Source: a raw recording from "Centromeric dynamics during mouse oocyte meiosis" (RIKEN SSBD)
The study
The dataset holds confocal time-lapses of living mouse oocytes, on SUMO, PIAS ligases, Sgo2 and PP2A at centromeres, and on centromeric cohesion.

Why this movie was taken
It is one of several recordings of oocytes expressing mNeonGreen-PIAS(dn)-Rec8f-CENP-C, a dominant-negative PIAS tethered to kinetochores through what is, by its name, a cleavable Rec8 fragment. Companion movies use a version named non-cleavable (nc). Left panel: fluorescence, with the fusion in green and chromosomes (H2B-mCherry) in magenta, as a maximum projection of 10 planes 2.6 µm apart, so depth is lost. Right panel: transmitted light, middle plane only. The field is 30 µm (0.119 µm per pixel), so only part of the oocyte may be in view. There are 147 frames, about 6.02 min apart, from 0 to 879 min; no clock is printed in the frames shown. The stage at the first frame and any treatment times are not recorded. Whole-field jumps are probably the microscope re-centring on the chromosomes. Images are smoothed, gamma 0.8, with fixed contrast per channel, so a weak channel can show mostly background; bleaching is uncorrected.

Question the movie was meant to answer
The record states none; presumably, how do the chromosomes and the tethered fusion behave over time in an oocyte carrying the cleavable version?

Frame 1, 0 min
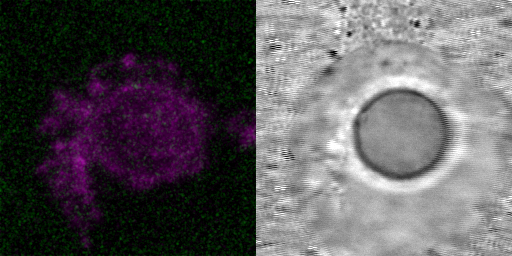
This mouse oocyte is still in prophase I, with its germinal vesicle (nucleus) intact. Transmitted light shows the nuclear boundary arching around a single smooth nucleolus about 11 µm across. H2B-mCherry marks decondensed chromatin, part of it wrapped around the nucleolus and the rest in clumps and strands through the nucleoplasm. No individual bivalents are resolved. A perinucleolar shell is typical of oocytes nearing competence to resume meiosis, but projection makes its completeness hard to judge.

On resumption, the envelope breaks down, bivalents condense and a spindle aligns them. In anaphase I, separase cleaves the cohesin subunit Rec8 along chromosome arms, so homologs part. Sgo2 and PP2A normally protect centromeric Rec8, holding sister chromatids together until meiosis II.

The fusion uses CENP-C to reach kinetochores, where dominant-negative PIAS should oppose local SUMO ligase activity. The Rec8 fragment is presumably a separase-cleavable linker, which would free PIAS from kinetochores at anaphase I while leaving CENP-C behind. The comparison with the non-cleavable version therefore probably tests when centromeric SUMOylation matters for cohesion. For now, mNeonGreen is barely above noise; a few faint specks over the chromatin could be centromeres but cannot be assigned, perhaps because the fusion is still scarce.

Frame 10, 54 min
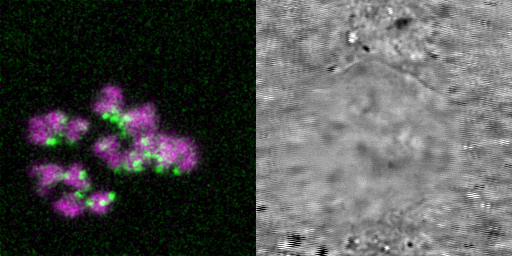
The oocyte has resumed meiosis: its germinal vesicle broke down between 12 and 18 min, when the nucleolus and rounded nuclear boundary disappeared. The nucleolus already looked less sharply edged at 12 min, through early disassembly or a focus shift. Its chromatin shell then collapsed, and by 36–54 min H2B-mCherry had compacted into brighter, rounded masses. These are condensing bivalents, some still overlapping in projection, in early prometaphase I. CDK1 activation normally drives both changes.

The PIAS fusion first appears as weak foci at 24 min and is bright by 36 min, at chromosome edges as expected for telocentric mouse centromeres. Such a rapid rise suggests that an existing cytoplasmic pool reached kinetochores once the envelope opened, so my earlier suggestion of scarcity now seems less likely. The fusion also spreads more weakly over the chromosome arms, from nothing at 18 min to a clear coat by 42–54 min, so tethering is not confined to kinetochores at this stage. PIAS probably has some affinity for chromatin of its own, or the fusion exceeds the kinetochore sites.

Many foci face the interior of the chromosome arc, perhaps drawn by unlabelled microtubules assembling there, or retaining clustering around the former nucleolus. No aligned plate has formed.

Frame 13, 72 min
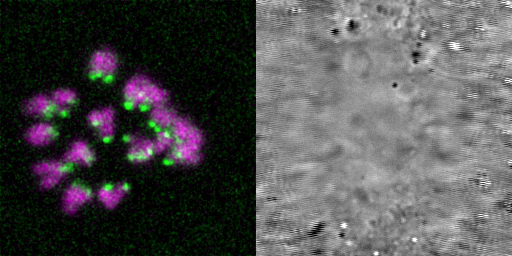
The bivalents are individualising and spreading outward as prometaphase I proceeds. In projection, the H2B-mCherry set lengthens along one axis from about 16 to 20 µm, while the left-hand cluster and the topmost mass separate step by step. The right-hand group still overlaps. Most bivalents now ring a chromosome-poor centre, centromeres inward and arms outward. In other mouse oocytes, a growing microtubule ball pushes chromosomes to its surface in this way, so I now favour that over clustering retained from the nucleolus, although tubulin is unlabelled.

Several bivalents show paired PIAS-fusion foci on the same inward side, probably the two homologous kinetochores before stretching. Stable biorientation therefore seems unlikely for most. The fusion stays at kinetochores, as expected with separase still inactive.

In transmitted light, a fine arc bordering the clear former nuclear region at 54–60 min fades by 72 min. My statement that the boundary had disappeared was too strong; envelope remnants or an organelle-exclusion border may have persisted.

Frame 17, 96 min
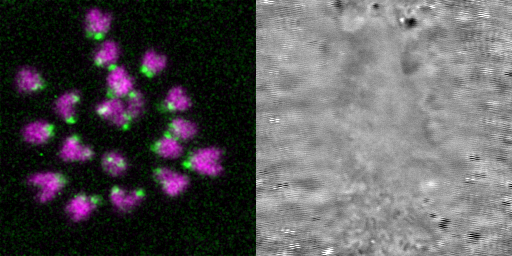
The oocyte is still in prometaphase I, and its bivalents have now largely come apart. The crowded right-hand arc resolves into single bodies mostly between 78 and 90 min, and about 19 can be counted at 96 min, close to the 20 bivalents of a mouse oocyte. The homologs therefore remain joined, with separase presumably still inactive.

The set also widens in both directions, from roughly 20 to 24–25 µm. Most outer bivalents keep their PIAS-fusion foci inward, and a few lie over the centre, one showing its two foci face-on. This fits chromosomes spread over an expanding microtubule ball, with arms probably pushed outward by chromokinesins, though projection cannot distinguish a ball from a disc.

Homologous foci vary in spacing without a common axis, so neither stable biorientation nor a plate is evident. The fusion remains bright at kinetochores while its coat on the arms has clearly faded since 54 min, so it is becoming more confined to kinetochores rather than simply bleaching. The topmost mass has split into two bivalents, so some foci I read as homologous pairs may have belonged to neighbours.

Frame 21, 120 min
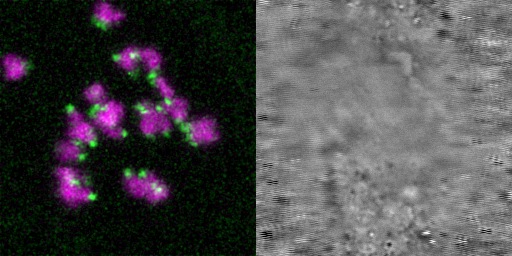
The first bivalents are now being pulled from both ends, so the oocyte is probably shifting from a microtubule ball toward a bipolar spindle. One bivalent, compact at 96 min, is elongated by 108 min with PIAS-fusion foci at opposite tips, and it probably remains so within the left group at 120 min. Its projected focus separation grows from about 1 to 4–5 µm, although turning out of the optical axis could contribute. A central bivalent at 108 min and a thin one on the right at 120 min share roughly the same orientation, which suggests a common spindle axis. Tubulin is unlabelled, and these attachments may still be corrected.

The ring meanwhile breaks up into crowded groups and a diagonal chain. This could be congression toward an equatorial belt seen obliquely, but no plate exists. Two bivalents remain outlying, their foci facing the group, and the topmost now nears the field edge. Stretched homologs stay joined and the fusion remains kinetochore-bound, giving no sign of separase activity.

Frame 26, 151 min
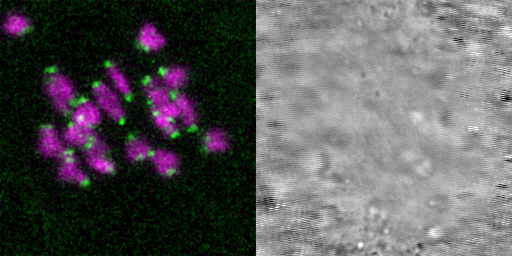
The spindle is becoming bipolar: many bivalents are now pulled from both ends along a shared axis, running from upper left to lower right. At 126 min most are still compact in two columns around an open centre. Elongated bivalents with PIAS-fusion foci at opposite tips become common between 132 and 144 min, and two central ones make the arrangement plain at 151 min, with projected focus separations near 5 µm. Homologous kinetochores therefore probably engage opposing microtubules, though in mouse oocytes such early attachments are often lateral and still corrected.

Bivalents have also moved into the former centre, forming a loose, broad belt across this axis rather than a tight plate. Three remain outlying, including one now separated on the right, with foci facing the group, so congression is incomplete.

The diagonal chain at 120 min ran nearly parallel to this axis, so my equatorial-belt reading was probably wrong. Stretched homologs stay joined and the fusion stays bound, as expected before separase activation.

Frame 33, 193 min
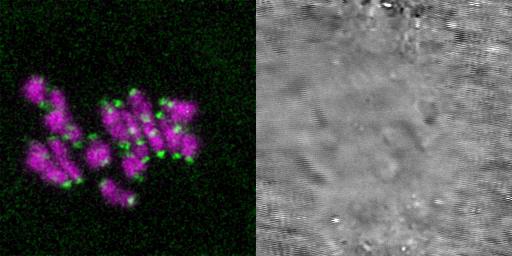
The oocyte remains in prometaphase I, and its spindle now appears more clearly bipolar while stragglers are drawn in. By 163–169 min most bivalents lie parallel and stretched, with PIAS-fusion foci at their tips and projected separations of about 5 µm. The spindle axis, inferred from their alignment, keeps its earlier orientation.

The bivalent left outside at upper left stays about 7 µm from its nearest neighbour until 169 min, then closes to about 3 µm by 193 min, probably by motor-driven congression or microtubule capture. The two other outliers join the right group, one of them almost at once.

Many right-hand bivalents now stand side by side across the axis, but a left chain and a lower bivalent still extend toward either pole, so there is no tight plate. The lower bivalents change between compact and elongated within 6 min, through unstable attachment or tilting. Homologs stay joined and the fusion stays bound, so separase activation is still not evident.

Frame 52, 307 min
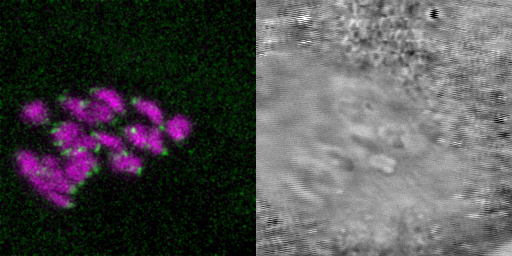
The spindle has biorientated most bivalents and begun to turn, but the oocyte has not gathered them into a tight metaphase plate. By 211 min the lower straggler and upper-left chain no longer stand apart, and the belt is at its most compact, roughly 10 µm across its short side. By 229–253 min many bivalents lie parallel, with PIAS-fusion foci at opposite tips about 4–5 µm apart, which suggests that opposed pulling is now widespread.

Their shared axis does not keep its earlier direction: it lies about 50–60° from the horizontal until 223 min and about 25–40° from 235 min onward. Because the bivalents tilt together, the whole spindle probably turned. The belt loosens over the same period, to about 15 µm at 265–277 min, with several bivalents standing apart at its ends, and tightens again by 301–307 min. Some of this may be the same belt seen from a new angle, or bivalents oscillating along the spindle. Some rounded bivalents could be tilted rather than unattached.

From 271 min, what is probably the oocyte edge enters at lower right, roughly along the spindle axis. The spindle may be starting to migrate toward the cortex, typically actin-driven in mouse oocytes, but field re-centring makes this tentative.

Homologs remain joined. The fusion's foci are dimmer but still kinetochore-bound, so bleaching could explain the loss and separase cleavage is not indicated.

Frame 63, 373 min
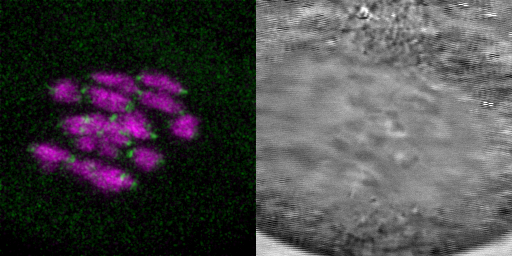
The spindle turns again within the oocyte without drawing its bivalents into a tight plate. Their shared long axis, about 25–35° to the horizontal at 313–343 min, swings to about 5–20° by 349–373 min, and the bivalents turn together, as expected if one bipolar spindle holds them.

The oocyte edge is now a clear arc below the chromosomes. The group's centre lies roughly 15 µm from it, compared with about 20 µm at 307 min. The edge moved in the opposite rotational sense to the bivalents, so rolling of the whole oocyte does not readily explain the turn. Off-centre drift therefore looks more likely, but the spindle now lies roughly parallel to the nearest cortex, which weakens my suggestion of pole-first migration.

Bivalents still sit end to end, two or three deep, with persistent outer ones. Congression seems incomplete; whether dominant-negative PIAS contributes cannot be judged without controls. PIAS-fusion foci remain at opposite tips of many bivalents, so homologs are still joined and separase is probably inactive.

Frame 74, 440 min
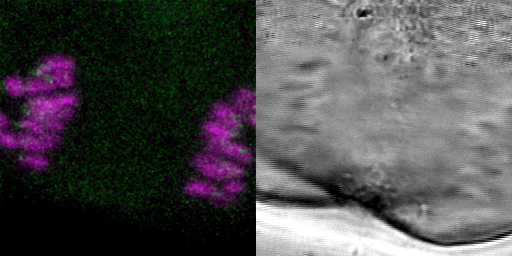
The oocyte has entered anaphase I: between 433 and 440 min the homologs parted into two sets, about 7 h after germinal vesicle breakdown. The spindle first tightened its belt, with lower stragglers joining by 409 min, and turned until the bivalents lay nearly parallel to the nearby cortex. By 427 min they formed a broad, slanted plate of parallel bivalents, PIAS-fusion foci still at opposite tips and one compact bivalent offset; at 433 min that bivalent too was in the plate, so my incomplete congression was resolved just before separation.

The sets are now about 22 µm apart with no lagging chromosomes visible between them, which fits abrupt loss of arm cohesion throughout, presumably by separase. Spindle elongation probably adds to poleward pulling. The cortex, smoothly convex at 433 min, is kinked between the sets, probably early asymmetric furrowing; which set enters the polar body is unclear.

PIAS-fusion foci fell sharply in the same 6 min, more than H2B-mCherry did, as linker cleavage and PIAS release would predict. The fall is not specific, however: kinetochore foci also dip as homologs part in companion oocytes carrying the non-cleavable version. Fast movement, clipped edges and changed depth may therefore explain much of it. Sister cohesion cannot be judged yet.

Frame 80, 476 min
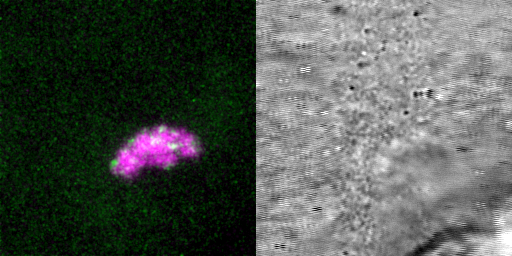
The oocyte is completing meiosis I and holding its remaining homologs compact as it passes toward meiosis II. By 446 min the cortical kink has become a deep cleft, with a line running inward that is probably furrow membrane. The other set is now out of view, so the finished polar body cannot be confirmed. The set being followed lies in extensive granular cytoplasm, which suggests it is the oocyte's own. A clear zone beside it is probably organelle-excluding spindle or midzone material.

From 452 to 476 min these chromosomes draw together into a curved mass about 11 µm long, and H2B-mCherry brightens as they pack. No nucleus or nucleolus re-forms, as expected because mouse oocytes skip interphase between the divisions; slight loosening of chromatin within the mass could not be resolved.

The PIAS fusion returns to these chromosomes, both as clearer foci and as a strengthening coat over the whole mass, so my inference of PIAS release at 440 min was too strong. Fresh binding from the cytoplasm, perhaps allowed by the fall in CDK1 activity at meiosis I exit, fits a coat better than fusion merely surviving at kinetochores. A similar coat appears at this stage in companion oocytes with the non-cleavable linker, so it does not report the linker's state. Sister cohesion remains unresolved.

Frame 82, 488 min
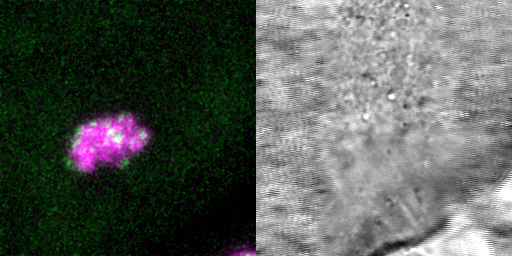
The oocyte has now placed its two chromosome sets on opposite sides of the cleft, so first polar body extrusion is well advanced. At 488 min a second H2B-mCherry mass enters at the field edge, beyond the dark cortical line and about 20 µm from the retained set. It is probably the polar body set; only its edge is in view, and complete abscission cannot be confirmed.

Fine parallel striations cross the clear zone near the cleft at 482–488 min, running roughly toward it. They are probably midzone microtubule bundles, supporting my spindle-remnant reading, though tubulin is unlabelled.

The retained chromosomes stay condensed, changing from a curved band to a slightly shorter, thicker clump, through compaction or rotation.

The PIAS fusion keeps its foci, many on the side away from the cleft, as expected if centromeres led poleward, and its coat over the rest of the chromatin is now about as strong as in early prometaphase I. Fusion has therefore been loaded again after anaphase, whether or not linkers were cut. Sister kinetochores are not resolved.

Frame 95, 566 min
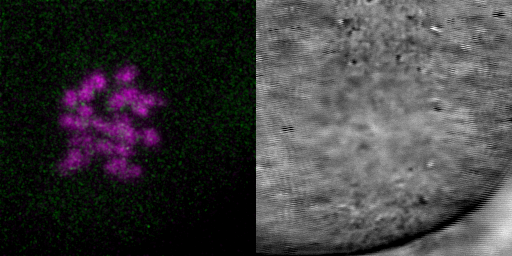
The retained chromosomes have entered what looks like prometaphase II, breaking out of their clump as a new spindle probably builds among them. They remain massed at 500 min, loosen at 512 min and scatter by 530 min, as expected when fresh microtubules capture and push them apart. This comes about 75–90 min after the homologs parted, close to the roughly 80 min reported for other mouse oocytes [PMC6680117]. The striations near the cleft are gone by 500 min, which fits midzone disassembly, and a broad organelle-poor zone now surrounds the chromosomes.

From 542 min outliers draw in, shrinking the group's width from about 21 to 12 µm, but no plate forms. This could be normal congression, or premature loss of sister cohesion leaving chromatids that cannot biorient. The bodies I can separate number in the high teens, nearer 20 sister pairs than 40 single chromatids, but overlap prevents a firm conclusion.

The PIAS fusion leaves the chromosome arms between 500 and 530 min, as the chromosomes individualise, while its kinetochore foci persist. A coat that came and went within about an hour points to regulated binding rather than bleaching. The foci then weaken by 548–566 min but stay above the cytoplasmic background. H2B-mCherry dims too, so depth or bleaching may contribute and renewed linker cleavage is not indicated.

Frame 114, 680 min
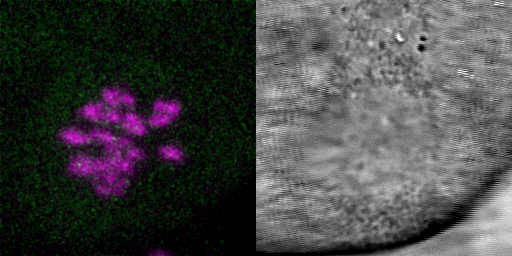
The oocyte has held its chromosomes in a spindle-like zone for almost two more hours without forming a metaphase II plate. In other mouse oocytes congression at this division takes about 70 ± 20 min [PMC6680117]; here it is unfinished nearly three hours after the chromosomes individualised. They spread again by 602 min into separate, elongated bodies lying roughly parallel, so the inward movement I noted after 542 min was not lasting congression. The organelle-poor zone becomes a clearer oval, with fine streaks at 602 and 680 min along much the same direction; these are probably microtubule bundles. The chromosomes fill much of this oval, however, so a spindle seen obliquely remains possible and could hide some alignment.

Between 644 and 680 min, one chromosome and a small cluster shift outward to one side, probably toward a pole. Untethered single chromatids could do this, but so could sister pairs attached to one pole. About 18–20 bodies are separable, which still leans toward pairs, with overlap limiting the count.

The PIAS fusion is weak but not absent: small foci among the chromosomes stand above the cytoplasmic background, most clearly at 626–650 min. Some fusion therefore remains at or near centromeres, but sister centromeres cannot be paired and the linker's state cannot be judged. A chromosome mass appearing near the oocyte edge at 644 min is probably the polar body's.

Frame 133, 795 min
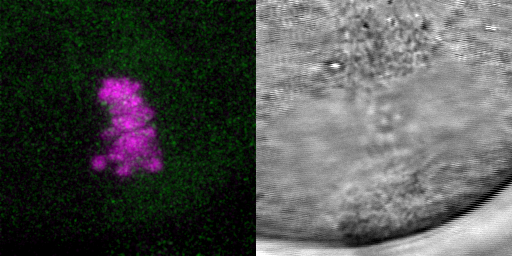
The oocyte has now gathered its chromosomes into what looks like a metaphase II plate, mostly between 722 and 753 min. The outward-shifted cluster is back with the group by 698 min and another outlier joins by 716 min. The set then narrows from about 12–13 to 7–9 µm within half an hour while staying roughly 13 µm long, and is 6–8 µm deep by 765–795 min. Alignment is not clean: at 746 min small bodies project on both sides, one stands apart at 753 min, and a rounded one lies off the plate at 795 min.

The organelle-poor zone lengthens on both sides of the band over the same half hour, as expected for a side-on spindle lying parallel to the nearby cortex. Together these changes suggest that a spindle previously seen obliquely swung into the image plane, so part of the sudden narrowing is probably a change of view, and some alignment may have come earlier.

Stable alignment normally needs linked sister kinetochores pulling against each other, so widespread premature loss of sister cohesion, which I raised earlier, now looks less likely. Some single chromatids could still sit at the equator. The PIAS fusion is only slightly above background, leaving sister centromeres unresolved. No anaphase II is visible, consistent with the usual metaphase II arrest.

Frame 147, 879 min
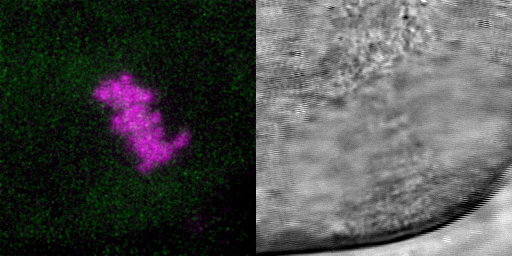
The oocyte holds a metaphase II plate to the end of the recording, as expected for arrest without fertilisation, but its alignment is not fully stable. Most chromosomes remain in a band, with no separation into two sets. One small body projects from it at 825 min, and at 831–837 min two H2B-mCherry bodies stand on opposite sides, about 5–7 µm from the plate's midline. Neither stands apart at 849 min, and another projects from the plate at 879 min.

These excursions suggest that some kinetochores are attached mainly to one pole, then pulled or pushed back. The opposing bodies could be separated sister chromatids or two unrelated sister pairs, so limited cohesion loss is possible, while widespread loss still looks unlikely.

The plate turns by roughly 20–25° within its organelle-poor zone, mostly between 813 and 843 min, probably as the spindle rotates. Chromatin near the oocyte edge at 867 min probably belongs to the polar body and has largely left the imaged volume by 879 min. The PIAS fusion falls close to noise on the plate, so its release cannot be distinguished from bleaching here.

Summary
This mouse oocyte completed meiosis I and reached what looks like a metaphase II arrest. Its germinal vesicle broke down at 12–18 min, and the chromatin condensed into bivalents. The PIAS fusion appeared on their kinetochores at 24–36 min and, more weakly, over their arms. The bivalents then spread into a centromeres-inward ring (72–96 min), probably around a microtubule ball, as the arm coat faded. As the inferred spindle became bipolar (120–151 min), it stretched bivalents between kinetochores at opposite tips. Linked homologs resisted this pull while the belt slowly and unevenly tightened, and the spindle turned in steps, at about 223–241 min and 343–361 min.

Homologs parted between 433 and 440 min, presumably because separase cleaved arm Rec8. A cleft formed by 446 min, and a second chromosome set lay beyond it at 488 min. Without re-forming a nucleus, the retained chromosomes regained a coat of fusion (464–506 min), lost it, and scattered by 530 min, probably on a new spindle. They remained unaligned past 680 min, formed a plate at about 722–753 min and largely held it to 879 min, with individual bodies still straying.

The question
Partly. The chromosome behaviour is clear: homologs stay joined through 433 min, separate by 440 min, and the retained set forms a probable metaphase II plate. The fusion is kinetochore-bound throughout prometaphase and metaphase I. Its foci drop at 433–440 min, as expected if separase cuts the linker, but return with a chromosome-wide coat by 464–506 min. Companion oocytes with the non-cleavable linker show a similar dip, return and later weakening, so none of these changes demonstrates cleavage here. One non-cleavable companion does keep clearer foci at the end than this oocyte, which is only a hint from single cells on separate display scales. Faint foci remain above background here until about 795 min. Sister kinetochores are unresolved, so cohesion is judged only indirectly: plate formation argues against widespread loss. Any effect of dominant-negative PIAS needs untethered and uninjected controls.

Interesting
1. *The fusion coats chromosomes twice.* It is near noise at 0 min, reaches kinetochores and arms within about 30 min of nuclear breakdown, leaves the arms during prometaphase I, and coats the chromatin again at 464–506 min. PIAS inhibition may therefore begin only at breakdown and be less kinetochore-restricted at these two stages. The coats are clear and occur with either linker; a cytoplasmic pool and cell-cycle control of binding are guesses. Test by photobleaching, blocking translation, CDK1 inhibition, or mutating PIAS chromatin-binding domains.

2. *Spindle turning before anaphase.* Bivalents rotate together from about 50–60° to 25–40° after 223 min, and to 5–20° by 361–373 min, ending roughly parallel to the nearest cortex. The spindle may be reorienting during off-centre migration. Turning is fairly certain, its cause is not. Test by imaging tubulin, actin and the whole oocyte, with actin or Arp2/3 inhibition.

3. *Slow, unstable metaphase II alignment.* A plate takes about five hours after the cleft appears, and almost four hours after the chromosomes individualise, against 70 ± 20 min for congression in other mouse oocytes [PMC6680117]. Bodies still stray at 825–837 and 879 min. This could reflect weakened sister cohesion, attachment errors, phototoxicity or normal variation, and an obliquely viewed spindle may have hidden some earlier alignment. The delay is likely, the cause is unknown. Test with several control oocytes, chromosome spreads with centromere staining, and tubulin imaging.

